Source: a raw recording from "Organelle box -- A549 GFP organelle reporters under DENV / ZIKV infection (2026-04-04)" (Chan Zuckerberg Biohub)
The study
Live A549 human lung adenocarcinoma cells, each well carrying one GFP-tagged organelle marker, were imaged in 3D every 6 h on a spinning-disk confocal under three conditions: uninfected, dengue virus and Zika virus. The collection lets organelles be compared across conditions.

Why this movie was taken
It is one of 8 fields of the dengue well (C2) for the NCLN line; Zika (C3) and uninfected (C1) wells were filmed too. Left: GFP-tagged NCLN, a marker for endoplasmic reticulum, as a maximum projection that may not span the whole cell depth, reduced in size, gamma 0.7; the brightest parts can saturate. Right: label-free phase reconstructed from brightfield, one plane. Scale 0.352 µm per pixel. Only 5 frames, at 0, 6, 12, 18 and 24 h after the first; filming began a few hours after virus was added, dose not given. No channel reports which cells are infected. Cells can move, divide or detach unseen between frames. Bleaching, drift and focus are uncorrected. Fields of one well may overlap and are not independent replicates. The field was not chosen for what it shows.

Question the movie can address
In a dengue-exposed well, do the ER reporter signal, cell shape or cell number change over 24 h, and if so, how?

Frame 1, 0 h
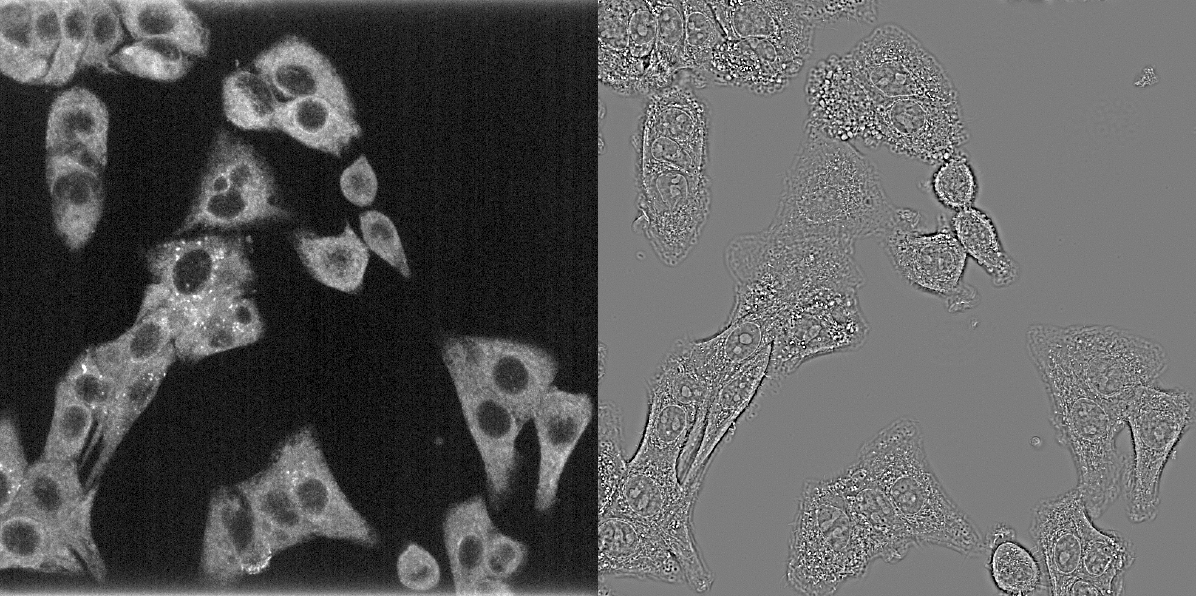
These A549 lung epithelial cells carry GFP on NCLN (nicalin), an ER membrane protein. In other work, nicalin partners with TMEM147 and NOMO at the translocon, where ribosomes insert multi-pass membrane proteins. The ER is continuous with the nuclear envelope, so the reporter should fill the cytoplasm, rim the nucleus and leave its interior dark. Dengue depends on this organelle: its RNA is translated into a membrane-spanning polyprotein there, it replicates in ER invaginations, and new particles bud into the ER lumen. The movie tests whether that load visibly alters the ER, cell shape or cell number over a day.

A few hours after virus addition, the ER looks largely intact: NCLN spreads as a fine haze through the cytoplasm, with rims around many nuclei. Most cells lie flat in small islands with open substrate between them, while a few are compact and phase-dense, perhaps weakly attached or near division. One spread cell holds several unequal nuclear compartments, probably from an earlier faulty division in this tumour line. Bright puncta cluster in the neighbouring strand of cells; they could be reporter aggregates, lysosomal GFP, autofluorescence or remodelled ER. With infection unmarked, none of these features can yet be attributed to dengue.

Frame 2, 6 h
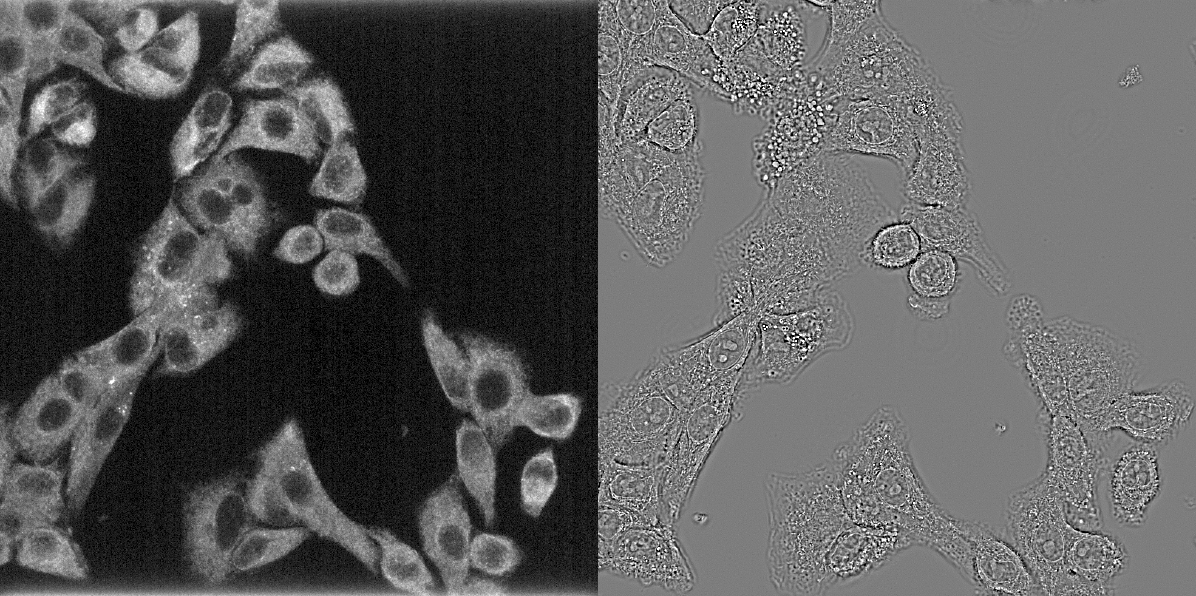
The population is still growing and moving, with no visible widespread damage from dengue. The narrow island at upper left, which already held three nuclei at 0 h, now appears as four smaller cells, fitting a single division, although arrivals between frames can't be excluded. Other cells have entered or spread, linking islands into longer chains. Two cells in the central trio are round, while the third has extended a long process, so the compact shape need not mean death.

In most cells NCLN still fills the cytoplasm and leaves nuclei dark, so the ER keeps its overall layout at this resolution. The exceptions are the two compact upper cells of that island, where NCLN is piled beside the nucleus to about 3.4 times the typical cell level. Thick cytoplasm or ER pushed aside by the nucleus probably contributes, but the round trio cells reach only about 2.1 times, so real ER gathering is also possible. It is weak evidence, because compact cells in the uninfected fields can look bright too. The multi-compartment nucleus persists, favouring a stable defect over a passing mitotic state. Puncta remain in the same strand, perhaps fewer, rather than spreading through the field as a general ER response would. Phase-dense vesicles crowd cells beside the upper island; they were present earlier and could be lipid droplets, lamellar bodies or vacuoles.

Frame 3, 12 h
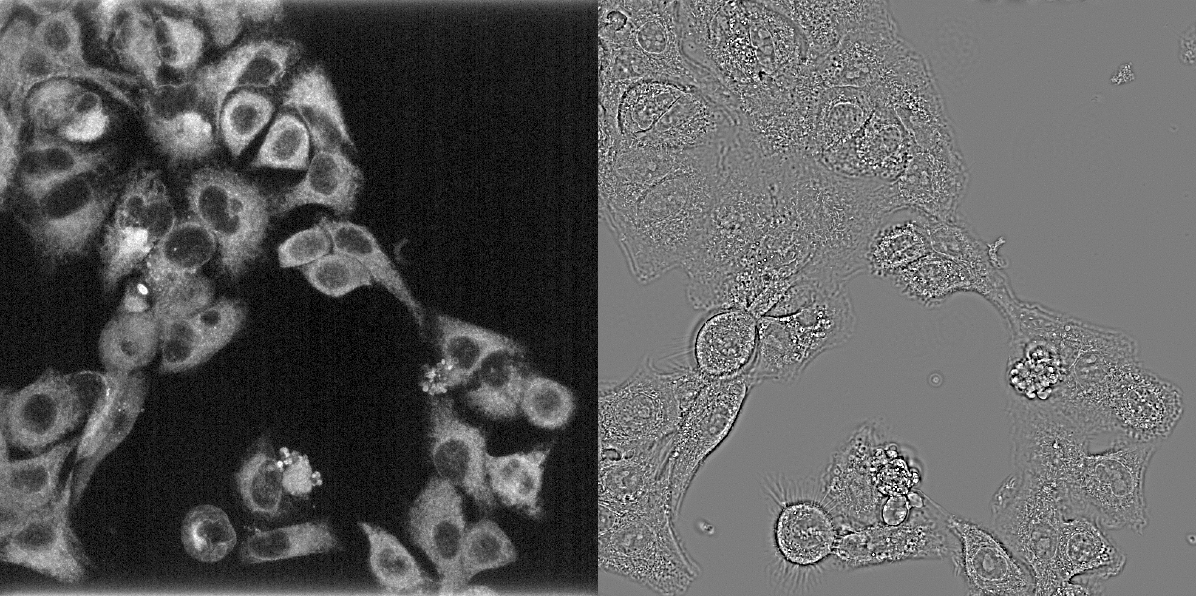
Some cells have now gathered NCLN into a dense mass beside the nucleus, while their neighbours keep an even ER. Three such masses, each roughly 115–150 µm², stand out in the upper-left group. One lies in the still-compact cell that was already bright at 6 h; the other two are in cells that look flat in phase, so thicker cytoplasm alone can't explain them. In other work, Zika and dengue concentrate ER into perinuclear replication compartments of 50–300 µm², which multiply from about 16 h of Zika infection [PMC10754076]. Infection is therefore a plausible guess, but ER stress or reporter crowding could also do this, and uninfected fields hold a few bright, mostly compact cells too.

Death now shows too: two cells or remnants have broken into clusters of NCLN-bearing blebs, one in the lower island and one in the right-hand chain, which suggests apoptosis. Growth continues alongside. The round pair in the central trio has flattened, and two similar cells in the upper island look like new daughters. Two other cells have rounded up, the lower one ringed by retraction fibres, so they may be entering mitosis or detaching. The vesicle-packed cells beside the upper island are no longer obvious; a flat mass-bearing cell lies in their place and may be one of them. Two deaths are too few to separate from background.

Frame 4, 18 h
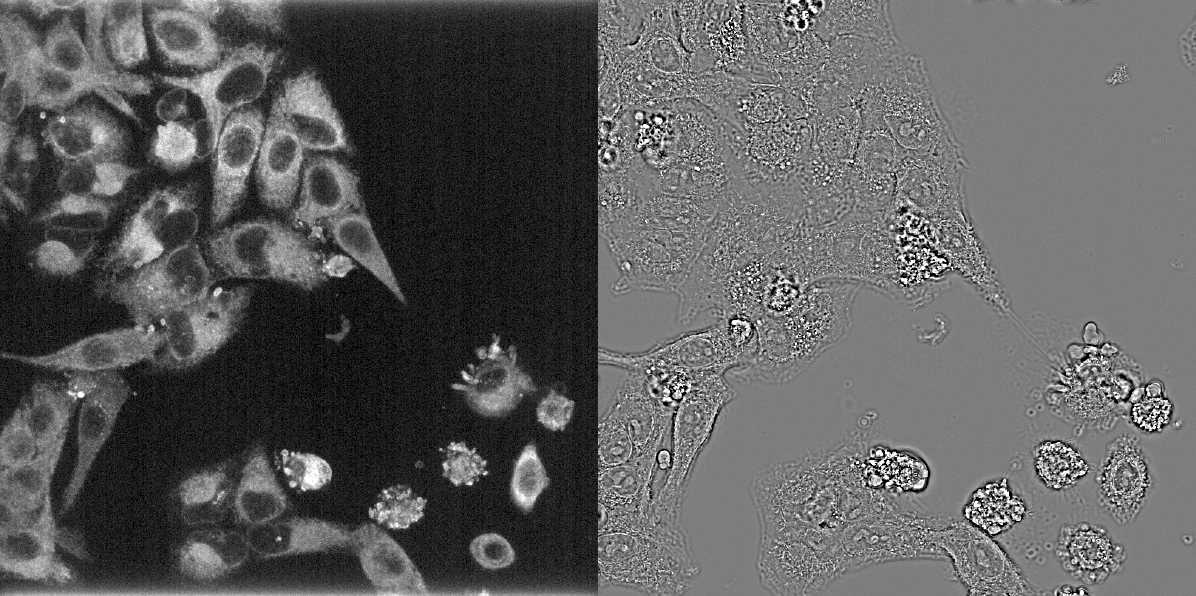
Death has become the main change. It is densest in the right-hand chain, flat and joined at 12 h, which has collapsed into rounded, granular or blebbing bodies that still carry NCLN; one tapered cell beside them keeps a smooth edge, and another keeps an ER-rimmed nucleus but already has a granular, fringed outline. Death is not confined there. Where two of the central trio had flattened, a granular heap with scattered NCLN fragments now lies against the third cell, which survives as a spindle. Separate granular bodies have appeared in the upper-left group and along the left-hand strand. This fits apoptosis, with some later loss of membrane integrity. Granular, phase-dense remains cover about 5% of the field, against 0.3% or less in three uninfected fields at this time, so the loss exceeds that background. Local viral spread could explain the clustering in the chain, but so could a shared clone or lost attachments.

In the upper-left group and lower island, more cells now hold compact perinuclear NCLN masses, with dimmer cytoplasm and thin nuclear-envelope rims around the dark compartments. ER has probably been drawn inward, a pattern compatible with dengue remodelling but not specific to it. Many of these cells remain flat, while most of the dying chain had even ER at 12 h, so a mass is not clearly a step toward death, though the 6 h gap could hide one.

The fibre-held round cell is gone, and two mass-bearing cells sit near its place, possibly its daughters. The other round cell probably respread as a spindle.

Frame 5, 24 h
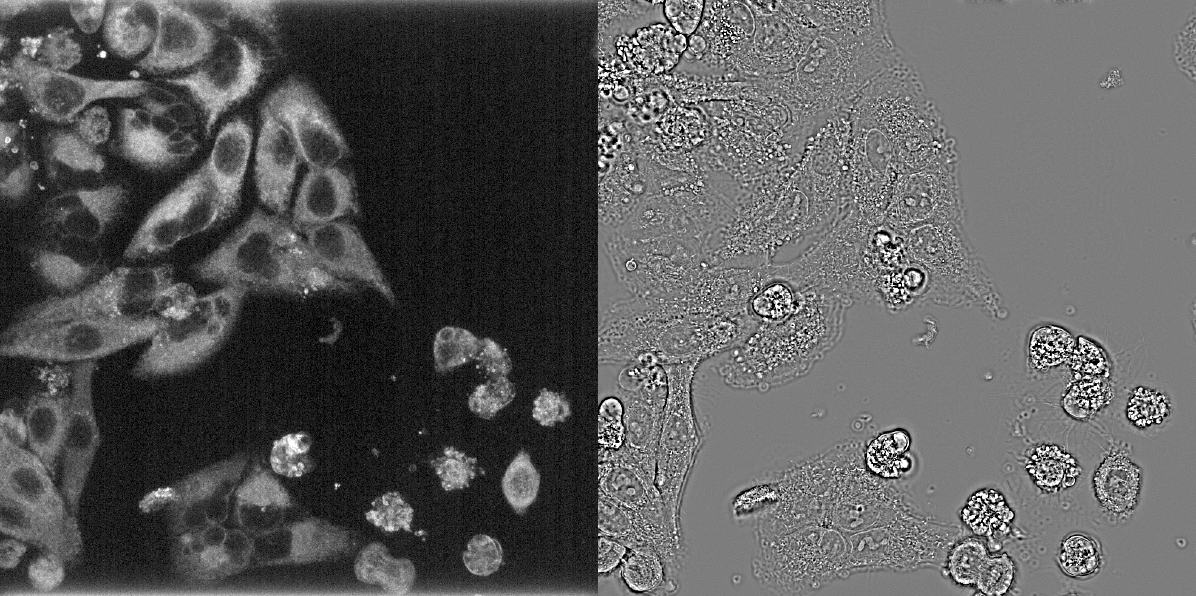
The ER is now being reshaped around subdivided dark compartments in more cells. A mass-bearing cell in the upper-left group has gone from a few NCLN-rimmed compartments to a cluster of about six, and similar but smaller clusters appear in the lower island and at the group's lower edge. In the lower island several of the large compartments contain nucleoli in phase, so they are whole nuclei with ER packed against one side. The small compartments show no clear nucleoli and could be nuclear lobes or fragments, or ER-bounded vacuoles; a DNA marker would be needed to tell. Uninfected cells of this line also show occasional two- or three-part nuclei, which fits the old defect in the first multi-compartment cell, but no six-part cluster stands out in three uninfected fields.

Death continues, with granular bodies multiplying among the upper-left cells where the first were visible at 18 h. Such remains now cover about 7% of the field, against at most 0.3% in those uninfected fields. In the chain, the blebbing cell's place holds three compact bodies, and the fringed cell has rounded into a granular ball, leaving one tapered survivor. The flat cell bridging to the lower island is now a rounded, two-lobed body, either dying or dividing.

Cells on the upper group's free edge keep oval nuclei and more even ER. Such uneven responses would fit asynchronous infection, and the contrast with the uninfected well makes a viral effect more likely, though no marker shows which of these cells are infected.

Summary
NCLN (nicalin) lies in the ER membrane, where dengue translates its polyprotein, replicates its RNA and buds, so the reporter shows the organelle the virus would load. At 0 and 6 h, a few hours after virus addition, most cells have an even ER that surrounds the nucleus, and the islands expand through spreading, movement and probable division; by 6 h two compact upper-left cells already show NCLN piled beside the nucleus. By 12 h a few cells hold a clear NCLN mass there, some of them flat, and the first two cells or remnants bleb as in apoptosis.

Between 12 and 18 h most of the right-hand chain collapses into rounded, granular bodies, two cells of the central trio appear to die, and scattered granular bodies appear in the upper-left group and left-hand strand. Masses appear in more cells of the upper-left group and lower island. By 24 h several of these cells carry clusters of dark, NCLN-rimmed compartments, and granular bodies multiply in the upper-left group. Cells at the upper group's free edge keep oval nuclei and fairly even ER. The population therefore moves from growth to a mixture of ER reorganisation, death and apparent health, while three uninfected fields kept filling with mostly flat, even-ER cells.

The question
Largely answered for what changes, not for the cause. The ER reporter changes mainly in distribution: NCLN concentrates beside the nucleus, perhaps from 6 h, clearly in some cells at 12 h and in more at 18 and 24 h, with dimmer surrounding cytoplasm. Its unevenness across the cell-covered area (standard deviation over mean) rises from 0.49 to 0.57–0.59 at 18–24 h, including dying cells, but falls from 0.49–0.53 to 0.43–0.46 in three uninfected fields. Mean signal there drops about 18% over 24 h, against 5–16% in the uninfected fields, so a change in total reporter can't be claimed, also because the projection may saturate and miss depth. Cell shape changes clearly, from flat, joined cells to rounded or blebbing bodies, starting at 12 h and strongest at 18 and 24 h, when granular remains cover about 5% and 7% of the field against 0.3% or less in the uninfected fields. Cell number seems to rise through 12 h, then flat cells are lost; reporter-covered area grows from 39% to 48% of the field by 12 h and then stalls, while uninfected fields reach 75–90% by 24 h. Net number is uncertain because cells overlap and cross the field edge. A second dengue field also shows NCLN masses, but less death. These differences fit infection, but with no infection marker and one well per condition dengue can't be proven as the cause, least of all in any single cell.

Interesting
1. Cells with NCLN masses keep thin rims around several dark compartments (18 and 24 h). Several large ones contain nucleoli and are nuclei; the small ones may be nuclear lobes, fragments or vacuoles. In other work Zika and dengue concentrate ER into perinuclear replication compartments [PMC10754076], and a Zika field of this dataset shows similar masses and compartments. A DNA dye, lamin and dengue NS3 or dsRNA staining, with electron microscopy, would separate these.

2. Death strikes the right-hand chain almost together between 12 and 18 h, mostly in cells with even ER at 12 h, yet one tapered cell persists at 24 h. Smaller sites die in the same interval. Local infection, shared lineage or lost attachment could explain the cluster; I am moderately sure it is real, but it is one patch. Imaging every 15 min with caspase and infection reporters would test it.

3. Cells packed with large phase-dense vesicles beside the upper island (0 and 6 h) are no longer obvious at 12 h, when a flat mass-bearing cell lies there. They may have consumed lipid droplets, which dengue can promote through lipophagy in liver cells [PMC3185800], or emptied vacuoles, moved or detached. A similar vesicle-packed patch fades between 18 and 24 h in an uninfected field, so the change need not involve virus. Confidence is low; lipid and lysosome dyes with close tracking would help.

